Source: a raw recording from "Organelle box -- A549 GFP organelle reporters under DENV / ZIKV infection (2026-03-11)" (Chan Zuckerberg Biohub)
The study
Live A549 human lung adenocarcinoma cells, each well carrying one GFP-tagged organelle marker, were imaged in 3D every 6 h on a spinning-disk confocal, in two uninfected wells and in wells given dengue or Zika virus. The dose is not given.

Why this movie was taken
It is one field from uninfected control well A6, one of 17 control fields with this marker, for comparison with dengue (well C6) and Zika (well D6) fields. It was not chosen for what it shows. Left: GFP-tagged GOLGA2, a Golgi apparatus marker, as a maximum projection that may not span the cells' whole depth, gamma 0.7, fixed contrast; the brightest parts can saturate. Right: label-free phase, one plane, reconstructed from brightfield. Four frames, at 0, 6, 12 and 18 h after the first frame; in infected wells filming began a few hours after virus was added. 0.353 µm per pixel in the original file. Cells can move, divide or detach unseen between frames. Bleaching, drift and focus are not corrected. The machine-predicted nucleus and membrane channels are not shown. Fields of one well may overlap and are not independent replicates.

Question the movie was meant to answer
Without virus, how do the distribution and brightness of the Golgi marker, and the cells' shape and number, compare across 18 h?

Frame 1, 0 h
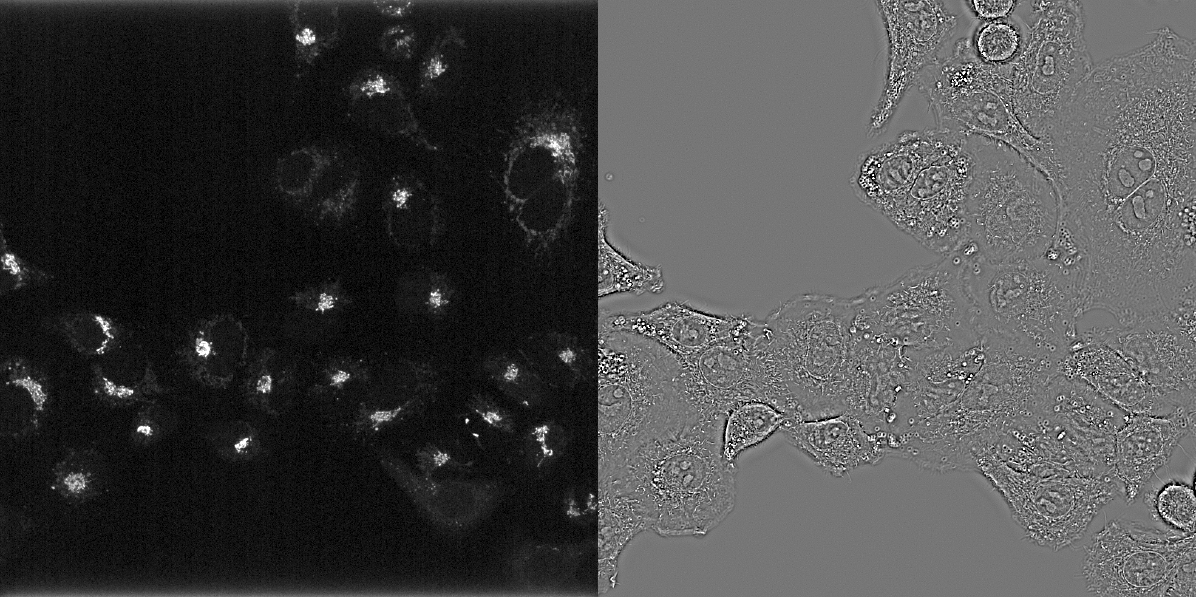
These are A549 lung carcinoma cells carrying GFP-tagged GOLGA2 (GM130), a matrix protein on the cis face of the Golgi, where cargo arrives from the endoplasmic reticulum. In other work, GM130 helps tether incoming vesicles and link stacks into a ribbon, which dynein gathers near the centrosome; the ribbon breaks up in mitosis and re-forms afterwards. Dengue and Zika virions assemble at the ER and mature through the Golgi, so the infected wells ask whether infection changes this organelle. This uninfected field shows what Golgi and cells do over 18 h on their own.

At the start, the cells form a loose, spread sheet with open ground to grow into. Most hold one compact Golgi beside the nucleus, some as a knot and others as an arc along the nuclear edge, consistent with intact ribbons. Variation already exists without virus: a very large cell with two nuclei has Golgi extending around both, while a granular cell and two flat cells near the sheet's lower edge show only faint, diffuse marker, perhaps from low expression or an altered Golgi. Near the top two rounded cells touch, one cut off by the field's edge, and both carry scattered Golgi fragments. Their likeness would fit sisters just after division, though poor attachment remains possible because phase shows no clear chromosomes. A third rounded cell at the lower side keeps bright Golgi clusters, so rounding alone need not dim or scatter the marker.

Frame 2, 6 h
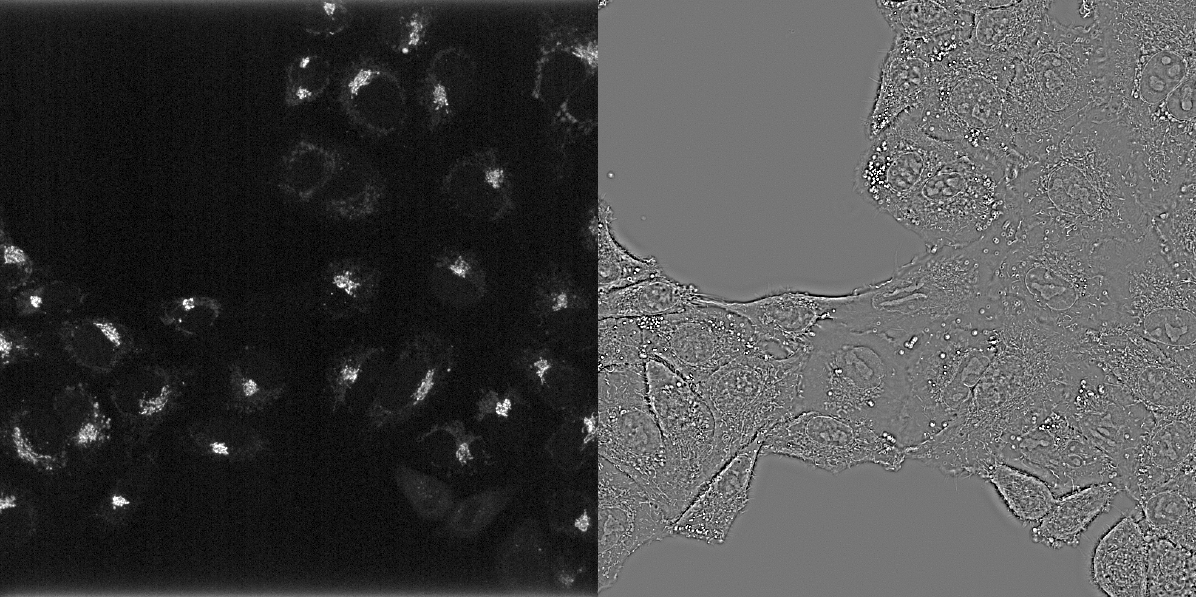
The sheet keeps rearranging and probably proliferating, while most cells still hold one juxtanuclear Golgi as a compact knot or an arc along the nucleus. GOLGA2 shows no general fading or dispersal. A cell stretched along the upper free edge keeps its Golgi compact, so migration and spreading here need not scatter the ribbon.

Where the flat cell with diffuse marker lay near the lower edge, two smaller cells now sit side by side, both similarly diffuse. They are probably its daughters; inheritance of the pattern would fit a lasting difference in tag expression or targeting better than a brief mitotic state, though the division fell between frames. The granular cell, which appears to have two nuclei, also keeps faint marker scattered around them.

The rounded pair near the top has probably spread rather than detached, since a flat cell and the pair occupied this corner before and three flat cells occupy it now. One of the three, a tapering cell on the free edge, has two separate Golgi spots about 11 µm apart. It holds roughly the place and outline of the flat cell that had one compact Golgi at 0 h, so its ribbon may have split, perhaps ahead of division. It could instead be a new daughter: in other work, Golgi re-forming in telophase makes two ribbons on opposite sides of each nucleus, which then fuse (PMC4679863).

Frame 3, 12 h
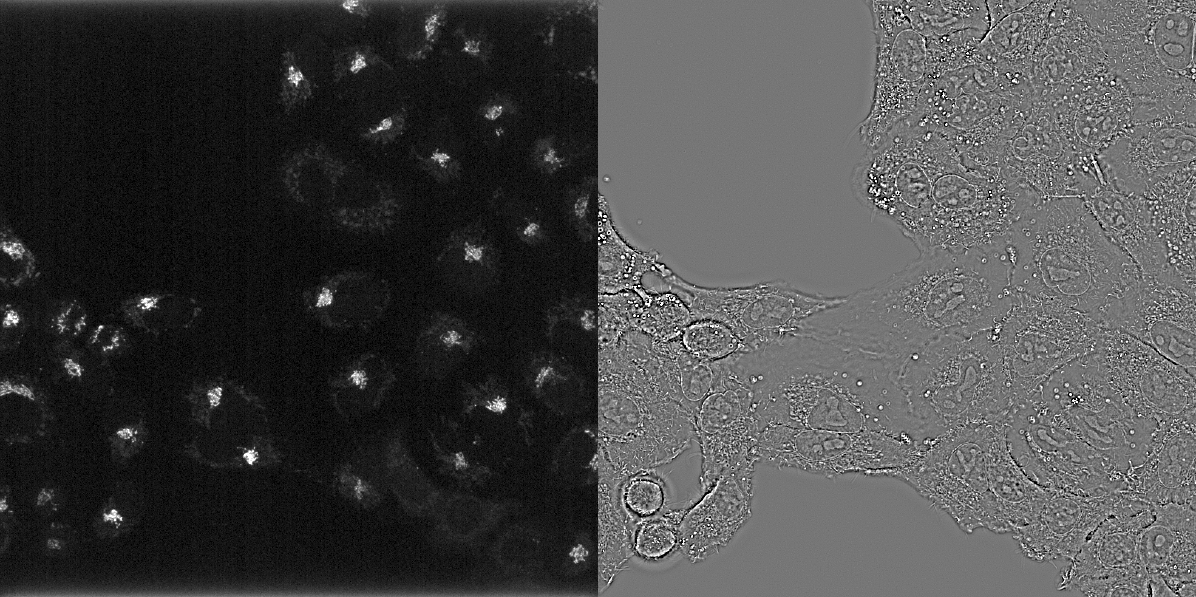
The uninfected cells are dividing and then rebuilding their Golgi. In the left part of the sheet, two neighbouring small cells, one still rounded in phase, each carry GOLGA2 as a broken ring of fragments. Their matching patterns suggest daughters late in or just after mitosis, whose stacks have not yet relinked into a ribbon. A second rounded pair at the lower left, with dimmer, looser clusters, is probably also newly divided, though rounding can lift Golgi partly out of the projected depth. Near the top, where one cell had two Golgi spots, there is now a single compact Golgi, consistent with reassembly.

More compact Golgi crowd the upper sheet, from division, migration or both, and the lower edge has spread outward. The diffuse cells there have flattened, and like the granular binucleate cell they keep their weak pattern, again favouring a lasting state over mitosis. Scattered Golgi therefore arises here without virus.

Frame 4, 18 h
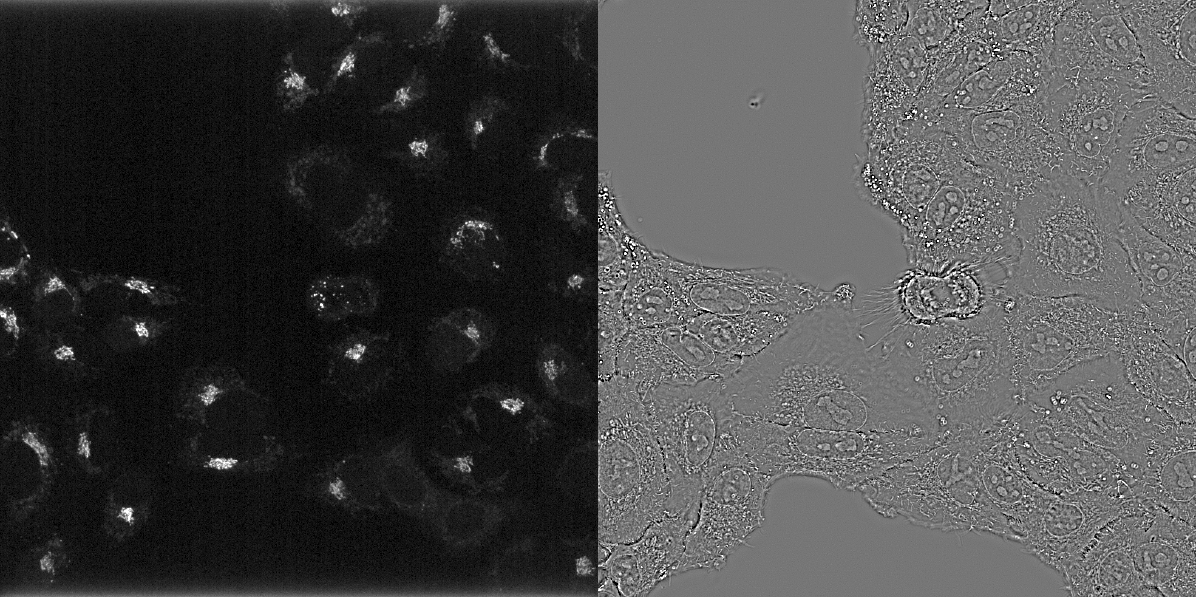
One cell caught in division now shows directly how mitosis takes the Golgi apart. At the junction between the two halves of the sheet, a cell that was flat with a compact Golgi at 12 h has rounded up on retraction fibres, and phase shows two facing bands inside it, probably chromosomes separating in anaphase or telophase, with a slight waist between. Its GOLGA2 is now discrete puncta over weak haze. In other work, CDK1 phosphorylation of GM130 releases the tether p115 (PMC9263219), which helps disperse the stacks. About 70% of the visible marker lies in one half, but the total is only about half that at 12 h, so the projection may miss part of this tall cell.

A flat cell in the right-hand sheet is probably just entering mitosis. Its Golgi, compact at 12 h, has loosened into an arc with outlying fragments, and the large nucleolus seen then has given way to an evenly grainy nucleus, as expected if nucleoli dissolve and chromatin condenses in prophase. Its nuclear outline persists. Ribbons are unlinked before mitotic entry in other work (PMC9263219).

The reverse step fits the left side: the broken rings are gone, and flattened cells there carry compact Golgi, suggesting that the daughters relinked their ribbons within 6 h. The lower-left rounded pair has flattened too. The diffuse cells remain diffuse, and most Golgi show no general fading.

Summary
A549 cells keep the Golgi as a ribbon beside the nucleus, dismantle it to divide, then rebuild it. In other work, GM130 (GOLGA2) on the cis-Golgi supports vesicle tethering and ribbon linking, while dynein gathers the stacks near the centrosome. At 0 h, most cells in this uninfected sheet held one compact Golgi knot or arc, and they still did at 18 h; a touching rounded pair at 0 h had scattered fragments and had probably spread by 6 h. By 6 h, a flat cell with diffuse marker had been replaced by two similar cells, probably its daughters. At 12 h, neighbouring small cells on the left carried matching broken rings of Golgi, and a rounded pair lay nearby, consistent with recent division. By 18 h, cells there were flat with compact Golgi, suggesting relinking within 6 h. Also at 18 h, a cell rounded on retraction fibres held Golgi puncta, and two facing bands inside it were probably separating chromosomes. Another cell had a loosened Golgi and no visible nucleolus, probably entering mitosis. A few weakly labelled cells kept diffuse or scattered marker throughout.

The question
Without virus, GOLGA2 stays mainly compact and juxtanuclear in all four frames. Marked dispersal is confined to probable dividing or newly divided cells (0, 12 and 18 h) and a few persistently weak cells. The typical Golgi in the field carries about a quarter less marker at 18 h than at 0 h, with a similar or larger drop in three other uninfected fields. Yet most Golgi that could be followed in single cells kept their signal, so smaller daughters and turnover of cells in view may explain more of the drop here than bleaching. Infected fields should be read against this baseline. Most cells remain flat and spread, with transient rounding at 0, 12 and 18 h. Compact Golgi lying wholly inside the field rise from about 23 to 29, fitting proliferation, though migration across the field edge also contributes. The sheet grows from about 63% to 73% of the field, mostly by spreading at its lower edge, while the upper-left gap narrows but stays open. The movie answers clearly for distribution and shape, partly for brightness and number, because saturation, focus and merged or split clusters limit both. One field cannot show how infected wells differ.

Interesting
1. Diffuse GOLGA2 seems to pass from one flat cell to two probable daughters and persist to 18 h. Similar diffuse cells appear in other uninfected fields, in this well and another. This could mean low or mistargeted tag, or an altered Golgi. Persistence is fairly certain, inheritance moderately so. Filming every few minutes, then staining endogenous GM130 and a trans-Golgi marker, would separate these.

2. The granular cell, apparently binucleate, keeps dim, scattered marker around its nuclei, whereas the very large binucleate cell at 0 h had bright Golgi around both. Another uninfected well also holds a binucleate cell with scattered marker throughout. Two nuclei alone therefore need not weaken the signal; stress or senescence might. The cause is a guess, and the granular "cell" may be two neighbours. Membrane, centrosome and senescence staining would test this.

3. The dividing cell at 18 h shows about 70% of its visible marker in one half. Daughters might inherit unequal Golgi, but confidence is low because only about half the marker seen at 12 h is in view. Full-depth, fast imaging with a chromosome dye, summing marker per daughter over many divisions, would decide.

